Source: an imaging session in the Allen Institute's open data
# Motor cortex follows a water spout while the neuron that moves it fails to learn

For 25 minutes, a thirsty mouse could bring water to its mouth only through the activity of one neuron in its motor cortex. Mice usually get better at this within minutes. This one did not. The chosen neuron burst about three times a minute from start to finish, no more often than it had at rest.

The cells around it were far from indifferent. Ten of its 25 recorded neighbours answered a single half-millimetre step of the spout, one of them within a tenth of a second. Others marked licking and drinking, and the population stayed altered for about 12 seconds after a reward, at least half of which the mouse usually spent licking. News of the spout and of the water therefore reached this patch of cortex promptly. The neuron that controlled both seemed to take no part in it. The session shows what the circuit looks like when feedback arrives and learning does not follow.

## The circuit and the task

The 26 cells lay 125 micrometres deep in primary motor cortex, near the top of layer 2/3, in a five-month-old female mouse. Excitatory neurons in this layer combine input from other cortical areas and the thalamus, and pass it to the deeper cells that send out motor commands. Here they made the calcium indicator GCaMP6s, which brightens when a cell fires. Activity is given below as a percentage of each cell's resting brightness.

One cell, the conditioned neuron, was linked to a motorised spout. Each trial began with the spout being pulled back and a tone sounding. The spout then advanced in steps of about half a millimetre, which came faster the further the cell's brightness rose above a threshold. If it covered 6 millimetres, about 11 steps, within ten seconds, a lick released water. The next trial waited until the cell was below threshold. The mouse completed 101 trials. The same cells had been watched for almost five minutes of rest shortly beforehand.

In published work with this task, the conditioned neuron roughly doubles its activity within 40 trials, and the success rate rises by an average of 23% (Daie and colleagues, 2026 preprint). That study linked the change to altered local connections, especially of cells active before the trial starts.

This session had an extra ingredient. After every trial, rewarded or not, blue light came on for about 2.4 seconds, and the cells could not be seen while it shone. The records call it photostimulation but do not give its purpose or target, nor how much training the mouse had already had.

## The conditioned neuron earned water without changing

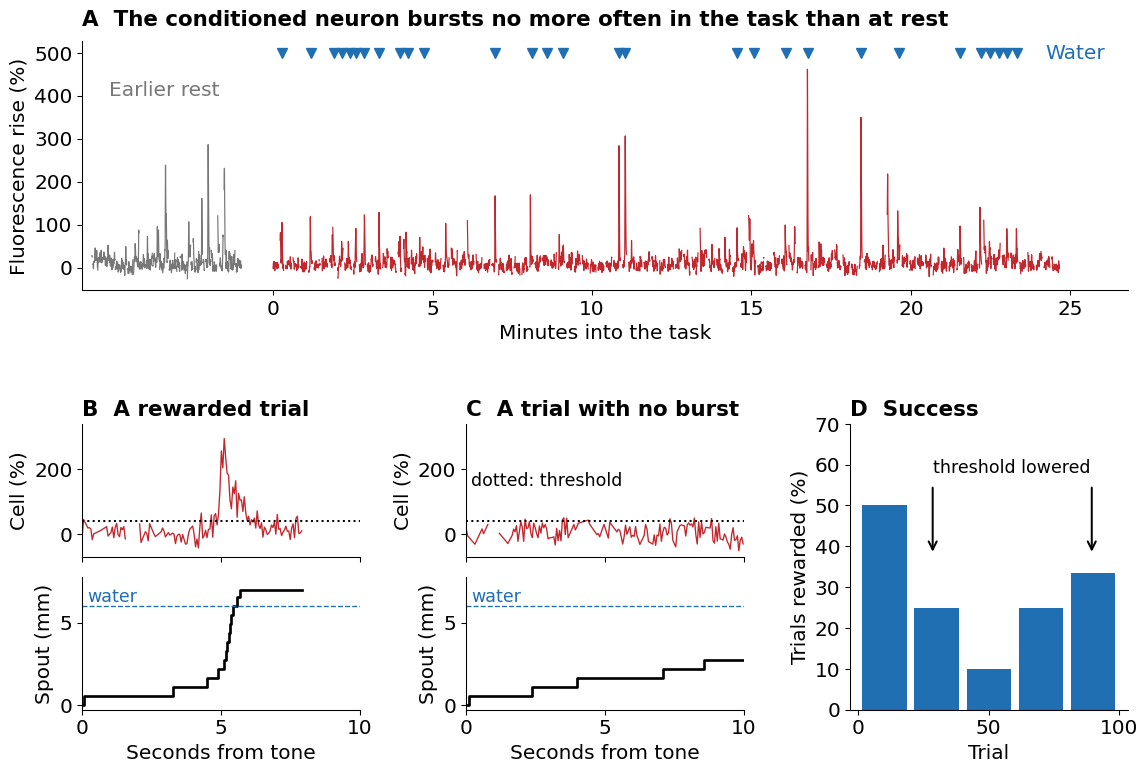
The conditioned neuron worked in brief bursts, counted here as rises of more than 50%. A typical burst nearly doubled its brightness and lasted 1.5 seconds. Bursts decided the outcome. Of 35 trials with a burst, 27 ended in water, typically just over a second after the burst began. Of 66 trials without one, only two did.

Yet the bursts did not multiply. The cell produced 3.0, 2.5 and 2.7 per minute in successive thirds of the task, against 4.1 per minute at rest, a difference within chance. Its mean activity had no trend across trials (rank correlation −0.01), even over the first 40. It did not respond to the start of a trial, and its bursts fell anywhere from 0.2 to 8.4 seconds after the tone.

Success came on 10 of the first 20 trials, fell to 2 of 20 in mid-session and recovered to 7 of the last 21. An early run of nine rewards in 13 trials, just after the drops were made larger, did not last. The cell's resting brightness faded by a fifth, as did its neighbours', and this made the task harder. Despite one lowering, the threshold drifted from about 40% above the resting level to about 55%. The late recovery is poor evidence of learning, because it followed a second lowering. The mouse still wanted the water: it collected all 29 rewards within 0.3 seconds of the spout's arrival.

The simplest reading is that the cell went on producing its ordinary spontaneous bursts and the apparatus paid out when one happened to fall inside a trial.

## Its neighbours registered single steps of the spout

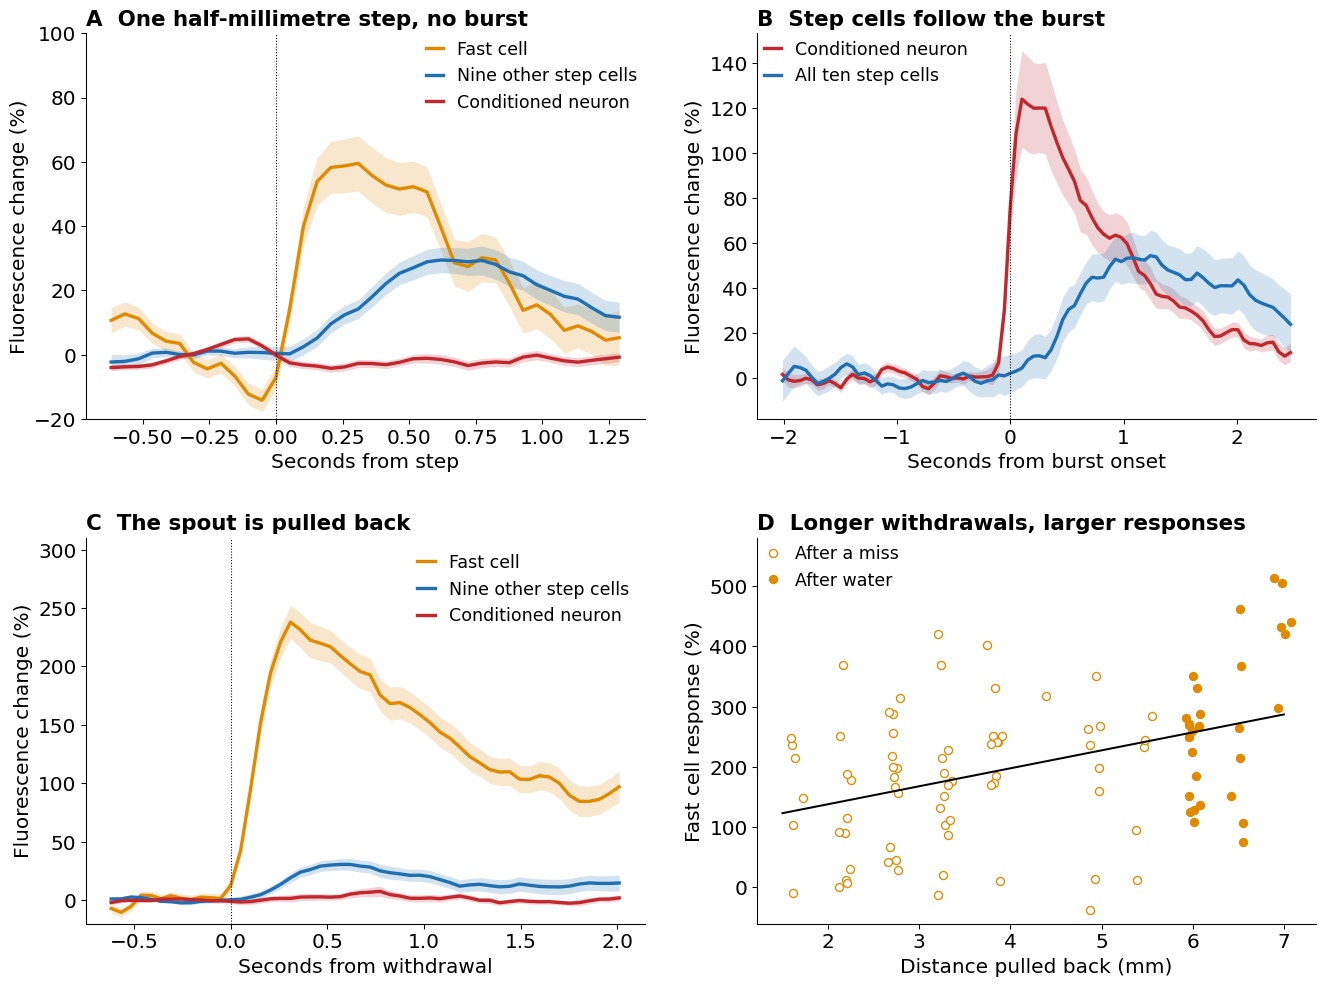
The threshold sat close to the noise in the conditioned neuron's signal, and two thirds of all steps occurred outside its bursts. Even on trials with no burst, the spout typically crept forward six steps. Most isolated steps followed a momentary flicker that lacked the slow decay of a real calcium signal. About one step in eight came with no recorded crossing of the threshold at all, usually at the start of a trial or after a three-second pause. These accidents separate two things that the task normally ties together, the firing of the cell and the movement of the spout.

Across 160 isolated steps, well away from any burst or lick, ten of the 25 neighbours brightened more than they did at comparable moments without a step (panel A; shading in the figures shows the standard error). These step cells rose by 6 to 49% on average. The conditioned neuron showed only the flicker that preceded the step, and no response after it.

The responses came at different speeds. The strongest, in what can be called the fast cell, reached half its height 0.08 seconds after the step. Six cells did so between 0.3 and 0.4 seconds, and the other three were too weak or variable to time. Much the same cells responded in both halves of the session (correlation 0.74), and the group showed no clear weakening with time.

The cells followed the spout and not the flicker. After 49 isolated steps with no threshold crossing, the group rose by 23%, as much as after other steps. After 36 flickers that failed to move the spout, it did not rise. Brain movement is an unlikely cause, since the tissue moved no more after a step than at other times, and nine of the ten responses survived removal of the background glow shared with quiet cells. If a response must also exceed any trend already under way, only two or three cells pass individually, although the slower cells still pass as a group. Seven of the ten also responded at the start of trials, when the apparatus itself pulled the spout away.

A sensory route is plausible. In the published version of the task, a pole on the spout lets the whiskers feel its position, and parts of mouse motor cortex receive dense input from whisker sensory cortex (Sreenivasan and colleagues, 2016). The fast cell probably reports touch, vibration or the sound of the motor. The slower cells may reflect the mouse's reaction, such as a movement of the whiskers or jaw. Face movements were not measured here, so that division is a guess.

## One cell reported spout movement in either direction

The fast cell gave its largest responses when the spout was pulled back (panel C). Its brightness tripled on average, and rose by more than 50% on 85 of 99 withdrawals. It was halfway up after about 0.1 seconds, before the logged start of the tone at 0.18 seconds. Since it also answered forward steps, which had no tone, what looks like a response to the starting signal is more probably a response to the spout moving.

Longer withdrawals gave larger responses: about 130% for 2 millimetres and 270% for 6 millimetres or more (panel D). The longest withdrawals always followed rewards, so distance and outcome are entangled. Distance was the better predictor, but among missed trials alone the relation was weak and uncertain (rank correlation 0.22).

The response did not habituate over the session. It averaged 187% over the first 20 withdrawals and 215% over the last 20. Repetition within a second was another matter. A step that came within half a second of the last added almost nothing, and rapid forward runs of about 4 millimetres raised the cell by only 74%, little more than a single step. The cell behaves like a detector of movement that breaks a stillness, probably driven by input from beyond the local group, with which it was almost uncorrelated.

## Bursts reached the neighbours by way of the spout

If the local circuit were building up to each burst, some neighbours should become active before it. None of the 25 changed reliably in the second before the 34 bursts that began during trials. Nor did the conditioned neuron have a close partner. Its strongest correlation with any neighbour was 0.18, against about 0.35 for the typical cell. It was not unusually isolated, though, since seven cells had weaker best partners.

After a burst the picture changed (panel B). The spout took its first step about 0.2 seconds in, and the step cells were halfway to their peak at 0.5 seconds. The apparatus responded with a variable delay, and the step cells waited for it. In the quicker half of cases the spout typically moved after 0.1 seconds, and they were halfway up at 0.4 seconds. In the slower half it moved after nearly 0.5 seconds, and they took 0.9 seconds, although the bursts were no smaller. During rest, with no task running and the step cells nearly silent, 16 bursts of the same neuron were followed by no change in them.

The likely path thus runs out of the brain and back: from the neuron to the motor, from the spout to the senses, and from there to the neighbours. Seen without the spout, the same activity could be mistaken for one cell recruiting a local assembly. What drives the conditioned neuron remains open. Its inputs could easily be among the many cells not recorded, and a lead of a few milliseconds would be invisible here.

## The task woke cells that were silent at rest

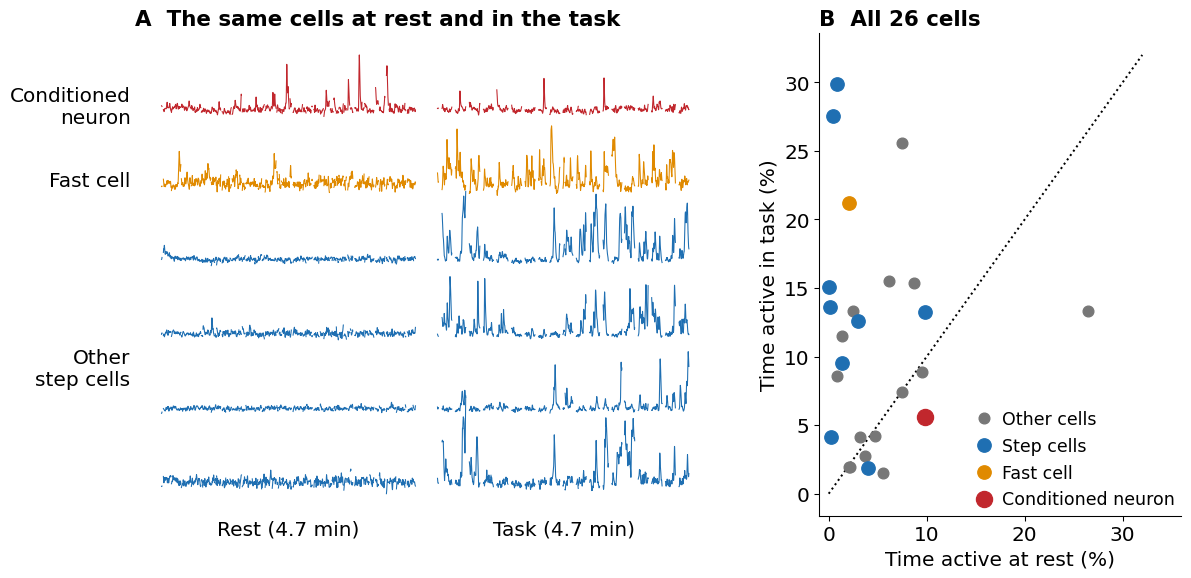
How active a cell was in the short rest period did not predict how active it would be in the task (rank correlation −0.11). The typical step cell was clearly above its noise for 1% of the rest period and 13% of the task. The two busiest cells in the task, active for 28 and 30% of the time, had each been active for about 1% of the rest period. The 15 other neighbours changed less, from a median of 5% to 9%.

The conditioned neuron did not join in. It was active for 10% of the rest period and 6% of the task, a difference within chance. As its neighbours woke, it slipped from the second most active of the 26 cells to the eighteenth. Losing sight of cells does not explain the reshuffle, because their resting brightness was almost identical at rest and at the start of the task.

The step cells were still active 7% of the time when the spout had been motionless for over two seconds. They may receive a sustained drive tied to alertness or readiness to lick, with the responses to movement added on top. The conditioned neuron appears to get little of either. Because the experimenter picked these cells by hand, the contrast may be sharper than in the population at large.

## Different cells marked approach, licking and drinking

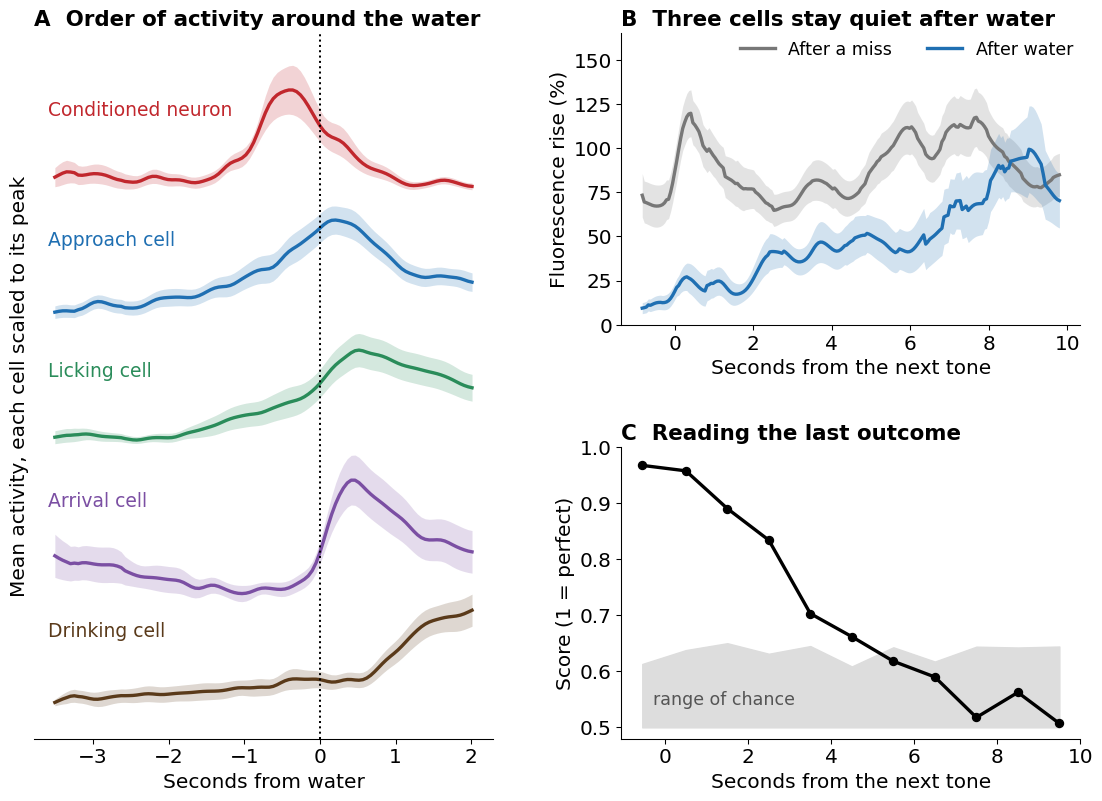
Averaged over rewards, different cells rose at different moments across about two seconds. Five chosen cells illustrate the order (panel A). The conditioned neuron reached half its peak 0.8 seconds before the water. An approach cell, one of the step cells, followed at 0.5 seconds before, and a licking cell at 0.1 seconds before. An arrival cell came about 0.15 seconds after the water, and a drinking cell a full second after.

Single rewards rarely showed the whole sequence. Each of the four neighbours responded clearly on 17 to 20 of the 29 rewards, and all four together on only five. The licking cell also owed its lead to trials on which licking began early. When water came with the first licks, it rose together with the arrival cell.

The approach cell was halfway up 0.15 seconds before the tongue first touched the spout, and the licking cell about a quarter of a second after. On seven occasions the mouse licked for more than a second without getting water. Both cells responded on all seven, on average at least as strongly as when water came promptly. Neither therefore needs a reward. The approach cell was also active when the spout was close but untouched, whereas the licking cell waited for contact.

The arrival cell was different. It rose by 77% on average when water came with the first licks and did not rise during dry licking. But it also ignored the water on the four trials where the mouse had already been licking for a while, which argues against a plain reward signal. It may mark the abrupt arrival of the spout, or an unexpected success. The drinking cell did rise clearly after the water on three of those four trials.

The licking and drinking cells, both dim at rest, brightened by more than 400% on average. Drinking shifted the brain by about 1.7 micrometres in depth, but shifts of that size at other times went with changes of only 8 to 13% in these cells. The order most likely mirrors the successive sensations and mouth movements of collecting water. Nothing here shows that each cell triggers the next.

## A reward lingered into the next trial

The next tone came about seven seconds after the water, with the blue light in between, and the circuit had not yet reset. In the following four seconds, six cells were more active after a reward than after a miss. They included the licking, arrival and drinking cells, and the fast cell, which had just answered a longer withdrawal. Three were less active, averaging 30% above their resting level after water against 91% after a miss (panel B). Two of those three were the busiest step cells. They took about eight seconds of the new trial to recover, some 15 seconds after the water.

Just before the tone, the population distinguished a preceding reward from a preceding miss almost perfectly. On held-out trials it scored 0.97, where 0.5 is chance and 1 is perfect. The score was 0.83 two to three seconds into the trial and fell to chance after about five seconds (panel C).

Some of the raised activity is surely the tail of drinking, drawn out by the slow indicator, since the mouse usually licked until about the time the spout was taken away. The quiet cells are harder to explain in that way. They were just as quiet after the nine rewards on which licking had stopped early. They stayed active after 13 near misses that brought the spout within two steps of the goal, so a close spout was not enough. Nor had they been quiet at the start of the rewarded trial itself.

When mice reach for food, the deep layers of motor cortex are known to hold the outcome of one attempt into the next (Levy and colleagues, 2020). Here a trace appeared in the upper layers, when the deciding act was a single neuron's burst. It need not be a memory in any strong sense. A brief spell of satisfaction, with less searching by the face and continued swallowing, could produce it. It had no detectable benefit: 34% of trials after a reward succeeded, against 26% after a miss, a gap well within chance.

## Why might learning have failed?

This is one session in one mouse, and it cannot settle the question. It does make two explanations unlikely. The mouse had not lost interest in water, and its motor cortex was not cut off from the spout or the outcome.

Three guesses remain. The first is that the feedback was misleading. Most steps did not reflect a burst, and the neighbours responded to those steps too, so the circuit was often told of progress that its neuron had done little to earn. Meanwhile, as the cell faded, the same burst earned less. Noise is unlikely to be the whole story, since mice learn the published task with the threshold lower still, at the cell's median resting brightness.

The second is that the conditioned neuron was poorly connected to the cells that the task engages. If learning strengthens routes from those cells, there may have been little to build on. Against this, conditioned neurons in successful sessions are deliberately chosen for weak responses at the start of trials.

The third is that the blue light interfered with plasticity. The mouse had received two brain injections of unrecorded content, and the light shone for 16% of the session. On missed trials, about a dozen cells were less active just after the light than before it, and none was more active; the conditioned neuron was unchanged. But the spout also stood still during that interval, and the same cells were nearly as quiet when it paused within a trial. With no light-free trials for comparison, the light can be neither blamed nor cleared.

